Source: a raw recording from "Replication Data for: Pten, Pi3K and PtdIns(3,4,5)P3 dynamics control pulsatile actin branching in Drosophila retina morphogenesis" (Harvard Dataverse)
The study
The authors film living Drosophila retinas (pupal stage inferred, exact age not recorded) by confocal microscopy, comparing wild-type eyes with eyes altered in Pten, Pi3K or Rac. Pi3K makes the membrane lipid PIP3 and Pten removes it. Other movies report F-actin, myosin II, Abi, PIP3, Rac1, Pi3K or Pten.

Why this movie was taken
It is one of several recordings of eyes mutant for Pi3K21B, the Pi3K regulatory subunit (deletion, EGUF method), for comparison with wild-type and pten3 eyes carrying the same marker. Grey is alpha-Catenin::Venus, marking adherens junctions. Single panel, face-on view; each ommatidium generally has four cone cells inside two primary pigment cells, surrounded by lattice cells and bristles. There are 60 frames about 60 s apart, 0 to 59.0 min, at a stated 0.106 µm per pixel (the copy is downscaled). No stimulus is recorded. Stacks were z-aligned, Gaussian-smoothed and z-projected; no drift correction is listed. The eye is curved and the slab thin, so dark bands, fading or changes in visible area may be focus drift or bleaching, and sudden whole-field jumps are probably movement.

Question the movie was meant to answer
How, if at all, do cell contacts and outlines change over about an hour in a Pi3K21B mutant retina, and does this differ from wild type?

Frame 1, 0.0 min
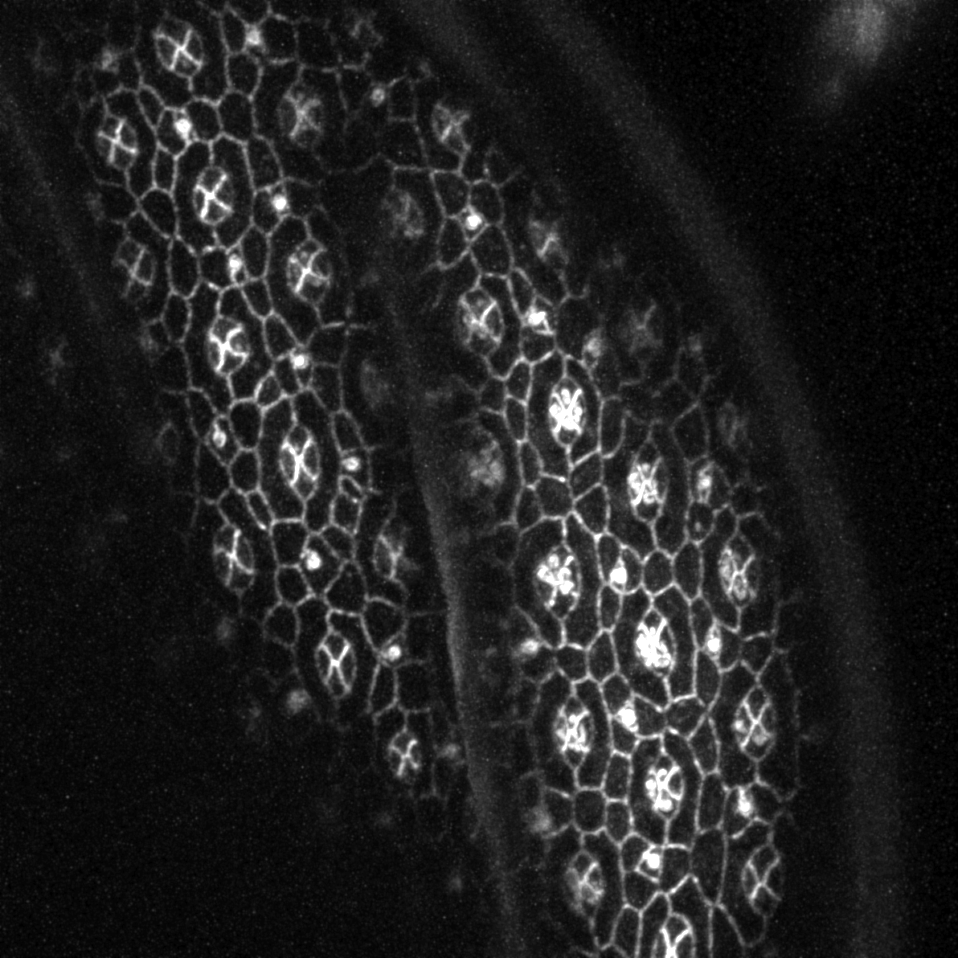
The pupal retina is an epithelial lattice whose cells hold their places through adherens junctions, where alpha-Catenin links E-cadherin to actomyosin. Four cone cells meet at the centre of each ommatidium, two primary pigment cells wrap them, and lattice cells and bristle groups fill the space between units. In wild-type retinas, lattice contacts shorten and re-lengthen over minutes as myosin contractility competes with branched-actin protrusion. PIP3 is thought to help set that balance, partly through Rac. Losing the regulatory subunit Pi3K21B should lower PIP3 production, so the movie asks whether these contacts still pulse, hold their length or exchange neighbours.

At the start the epithelium is intact and its main cell types are in place: cone-cell contacts form crosses, paired primaries enclose them, and continuous alpha-Catenin outlines the lattice cells. Compact bright spots between ommatidia mark bristle groups. Lattice cells vary in size and shape, with small cells clustered in places, but one frame cannot separate mutant effect from developmental age. Lobed, bright clusters within some cone groups are probably photoreceptor junctions just beneath, captured where the slab cuts deeper. The dark strip dividing the tissue probably reflects curvature or an overlying fold rather than missing junctions.

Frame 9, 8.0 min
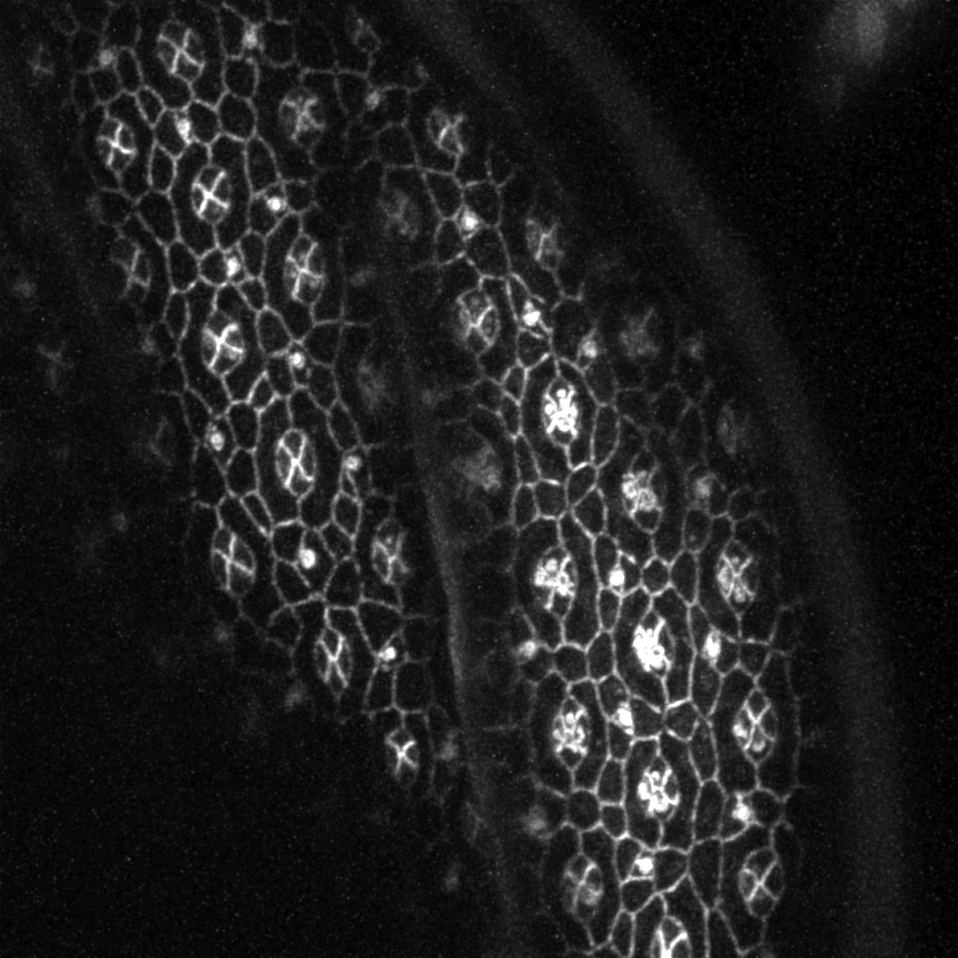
The mutant lattice is mechanically active, and some lattice cells are already changing neighbours while the ommatidial pattern holds. In the deeper half, a lattice cell lying between two ommatidia starts with its outer tip just touching the primary cell of the next unit. From about 2 to 6 min four cells meet there almost at a point, and by 8 min a short new contact joins the two lattice cells on either side, cutting the tip off from that primary. Close by, a bristle-group cell loses its short contact with a primary cell as the partner primary meets a lattice cell instead, and a third contact farther up, between two lattice cells, shrinks almost to a point. The new edges are only minutes old, so they could still reverse.

The contact between the two lattice cells that separate those ommatidia shortens by about a third by 7 min, and one small lattice cell beside a bristle group loses roughly a quarter of its apical area. Such local, uneven changes fit actomyosin tension being balanced differently at each contact, so reduced Pi3K activity has evidently not frozen the junctions; without a myosin or actin marker that cause is inferred. Alpha-Catenin stays continuous along well-focused contacts. The lobed, probably photoreceptor, junctions appearing in one cone group more likely reflect a small depth shift than remodelling.

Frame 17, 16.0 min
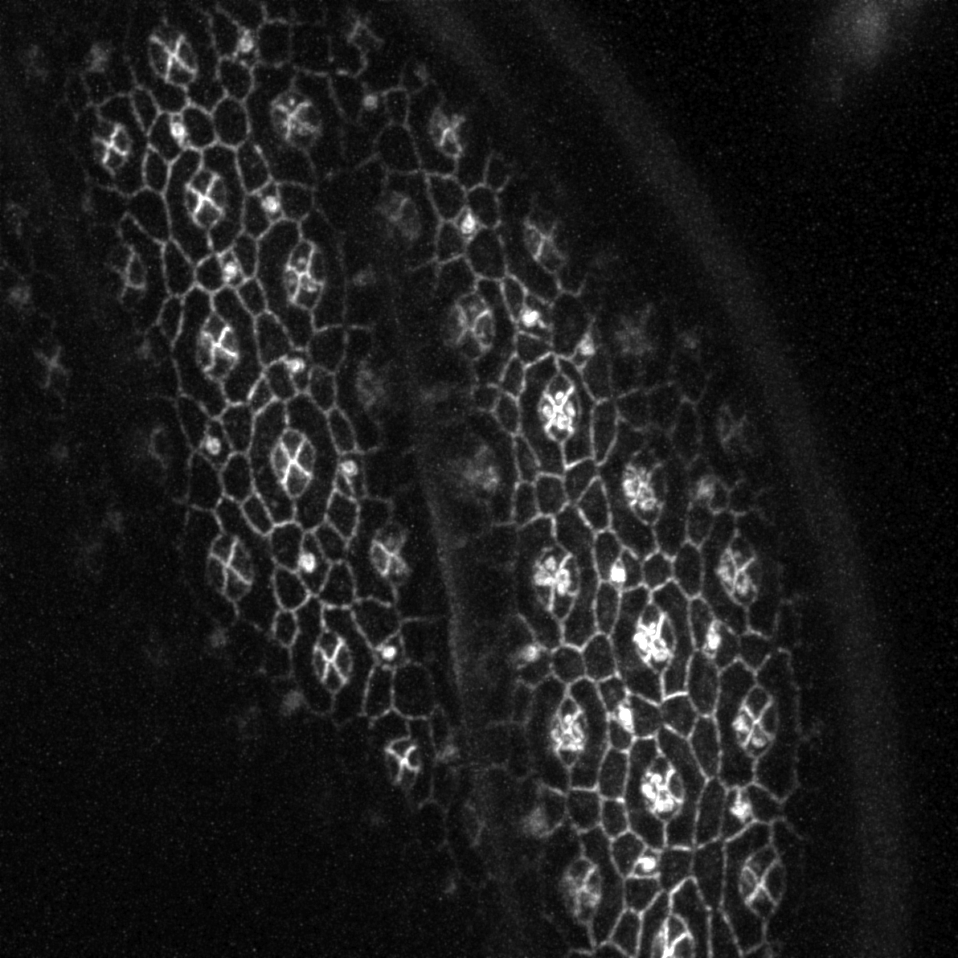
Three local neighbour exchanges settle into place in the deeper half, so this mutant lattice can replace a contact as well as stretch one. The new lattice-lattice contact at the tip of the cell between two ommatidia persists and is clearly visible by 16 min, keeping that tip away from the neighbouring primary. Beside the nearby bristle group, the new contact between a primary and a lattice cell also holds. Farther up, two lattice cells that met almost at a point at 8 min have parted: the lattice cell above them now touches a primary cell of the ommatidium below. Shrinking one edge and growing another across it probably needs contraction followed by renewed protrusion or relaxation, but neither is labelled.

Between the same two ommatidia, the contact joining the two lattice cells behaves differently. It is short at 8 min, nearly doubles from its 7-min minimum by 12 to 13 min, and is still long at 16 min, with the same two cells attached. The alpha-Catenin-rich edge at the tip of the upper primary pair becomes more prominent, to nearly twice nearby junctions, so adhesion is kept as the lattice reorganises. The small cell beside the bristle group remains compact. Cone crosses and primary outlines persist, and the changing cone-group clusters still fit a shift in sampled depth.

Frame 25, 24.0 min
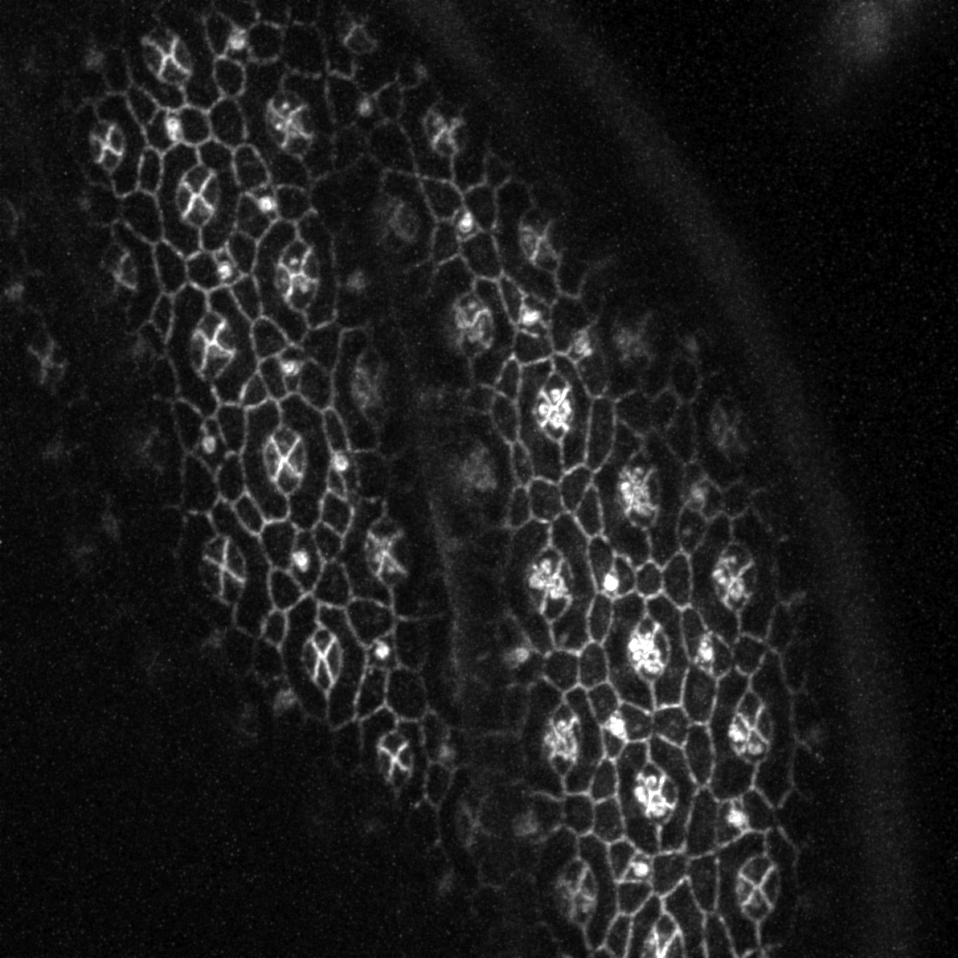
The contact between the two ommatidia followed earlier stays long for most of this interval and has barely begun to shorten by 24 min, with the same two lattice cells still attached. An extended contact can therefore last more than ten minutes here, which suggests that forces across it stay near balance rather than swinging straight back. The alpha-Catenin-rich edge at the upper primary tip loses part of its excess over adjoining junctions. Adhesion complexes may be redistributing as local tension changes, but a small depth shift could also dim it.

The three exchanged contacts persist. The new lattice-lattice contact at the tip of the followed cell lengthens, and farther up the edge between a lattice cell and the primary below still holds its former neighbours apart. The triangular lattice cell that lost its partner there becomes narrower while its neighbour rounds, so the exchange reshapes the cells around it. These edges have now survived about ten minutes or more, so they are not passing flickers. Cone crosses and primary outlines persist, and no contact visibly breaks. Whether such turnover differs from wild type needs matched movies.

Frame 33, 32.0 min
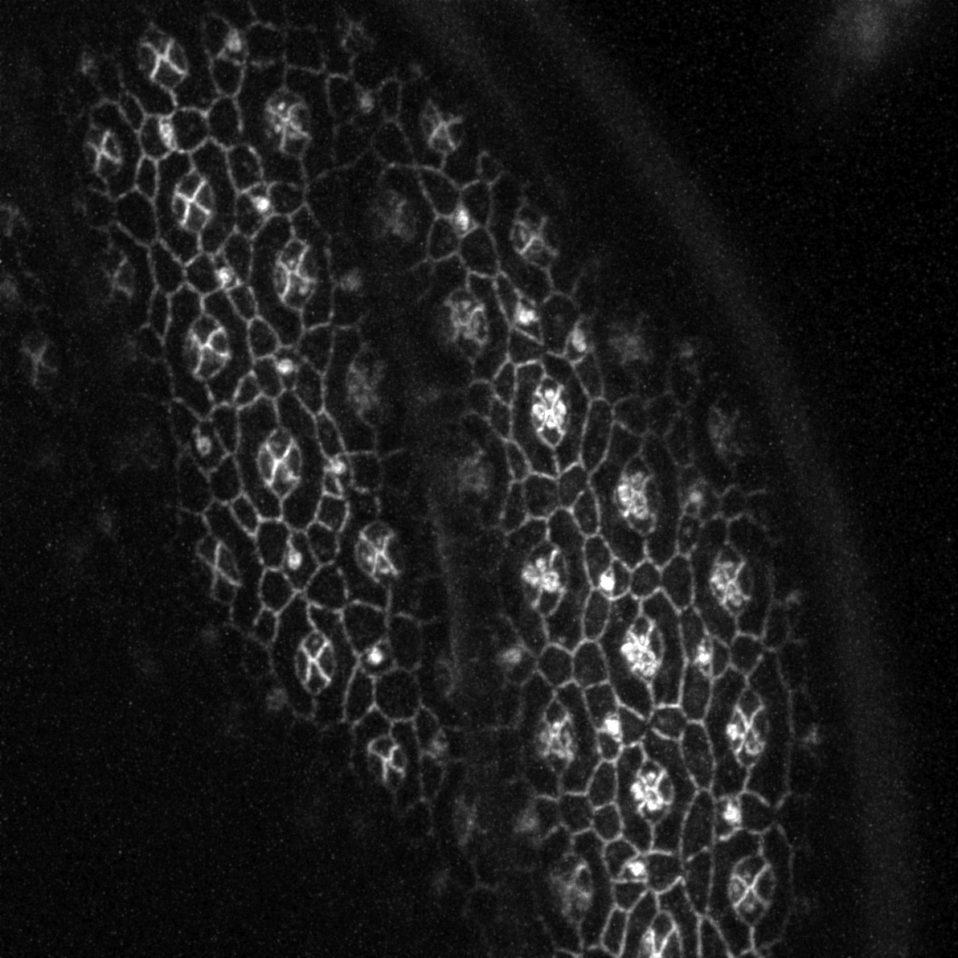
The followed lattice contact now shortens steadily, reaching about half its 24-min length by 32 min. The lattice cell away from the bristle group loses nearly a fifth of its apical area and becomes a flattened lens under the primary-cell tip. After a long extended phase this fits contraction gaining over protrusion at that contact, although strain from neighbouring units could contribute. The same two cells still meet there.

The exchanged contacts in the deeper half hold, so turnover of neighbours and reversible shortening proceed side by side in adjoining cells. In the shallower half, contacts beside one bristle group draw together by about 31 min, leaving brighter, converging junctions. Local actomyosin shortening could concentrate alpha-Catenin there, although tilt or depth could also brighten the edges.

Several cone-cell crosses in that half look less symmetric by 32 min, perhaps because the short central contact is lengthening. Their outer outlines also brighten, so a change in sampled depth is an equally good explanation. No junction ruptures, and paired primaries still enclose their cone cells, so adhesion remains intact despite uneven contact changes.

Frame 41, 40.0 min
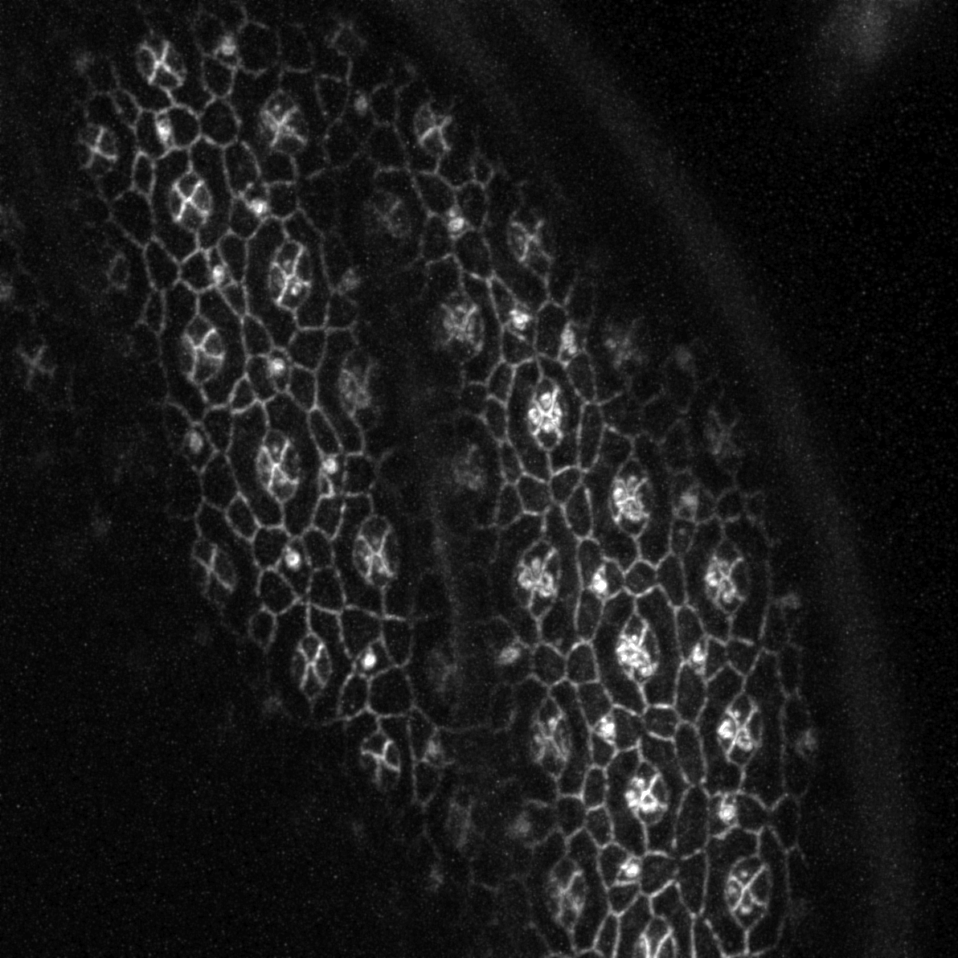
The followed lattice contact lengthens again, so its shortening was reversible. At 32 min the outlines still pinch together under the upper primary pair; they part from about 34 min, and by 36 to 38 min the contact has roughly doubled before easing slightly at 40 min. The bristle-side lattice cell supplies most of the change, gaining about a quarter in apical area, while its partner keeps nearly the same area and turns from a lens into a barrel. This contact has opened, closed and reopened with the same two cells attached. Two openings a little over 20 min apart cannot establish a period.

Falling contractility or renewed protrusion could drive the reopening, so a mutant lacking this regulatory subunit evidently can still re-extend a shortened contact. The alpha-Catenin-rich edge at the primary tip is about as prominent as at 32 min, so it does not simply follow contact length. In the shallower half, a very small lattice cell beside a bristle group shrinks to a little over half its 32-min area as its outline brightens, which fits local constriction but could include depth change. Cone crosses blur as deeper clusters appear, probably a depth shift, and the lattice stays unbroken.

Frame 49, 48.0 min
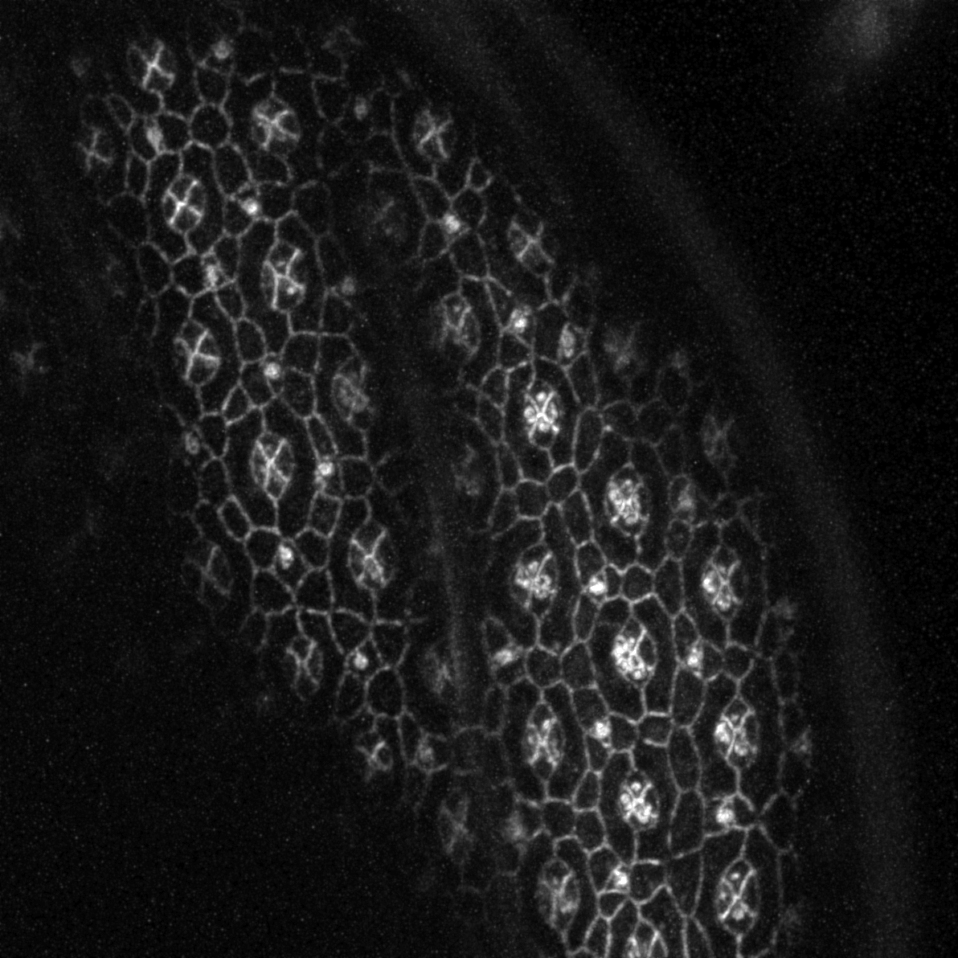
A neighbour exchange takes place in the shallower half. Below a bristle group, two lattice cells had been held apart by the bristle-group cell, which reached the primary cell below them. Four cells meet there almost at a point at about 40 to 44 min, then the bristle-group cell withdraws and the two lattice cells make a new vertical contact, clear by 48 min. Contraction of the old edge and growth of the new one would explain it, but the forces are unlabelled. The site stays in focus well enough to follow the edges continuously, so depth alone is an unlikely cause.

In the deeper half, the followed lattice contact lengthens and shortens unevenly, then falls to about half its 36-to-38-min length by 46 to 48 min. Its second opening thus lasted about 12 min. The primary-tip edge is most enriched in alpha-Catenin at about 43 to 47 min, as the contact starts to close. The very small lattice cell beside another shallower bristle group keeps shrinking and is no longer separately outlined by 48 min; constriction, exit from the surface or loss of focus are all possible.

Lattice outlines and a bristle-associated cell emerge along the dark strip, and a nearby cone cross sharpens as peripheral units fade. This supports the strip being intact epithelium at another depth.

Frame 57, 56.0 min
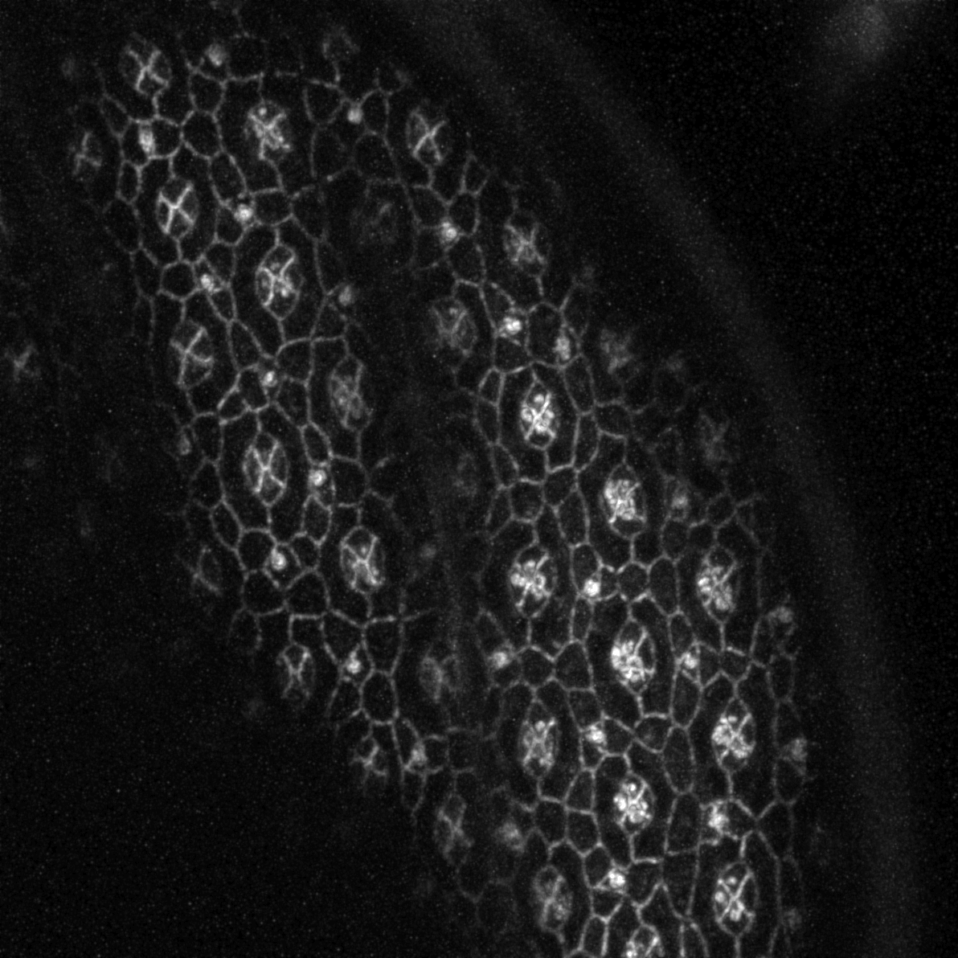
The new contact in the shallower half keeps growing, so that neighbour exchange is being consolidated rather than undone. The two lattice cells that met below the bristle group by 48 min share a longer vertical edge at 56 min, and the bristle-group cell has not regained the primary. Growth of the new junction could reflect protrusion along it or lower tension across it.

The followed lattice contact in the deeper half re-lengthens briefly at about 49 to 50 min, then shortens again. Its squarish lattice cell becomes pointed toward its partner, and from about 54 min their outlines converge almost to a point. The two cells still seem to meet there, so this site has not exchanged neighbours. Renewed actomyosin contraction could pull the contact in; weaker protrusion or strain from neighbouring units could do the same. In this mutant, one contact can therefore shorten and re-extend repeatedly on an irregular schedule while others are replaced. Whether either rate is abnormal needs matched wild-type measurements.

More lattice outlines appear near the upper end of the dark strip, and lobed clusters show in some shallower cone groups. Both fit a depth shift, and well-focused junctions remain continuous.

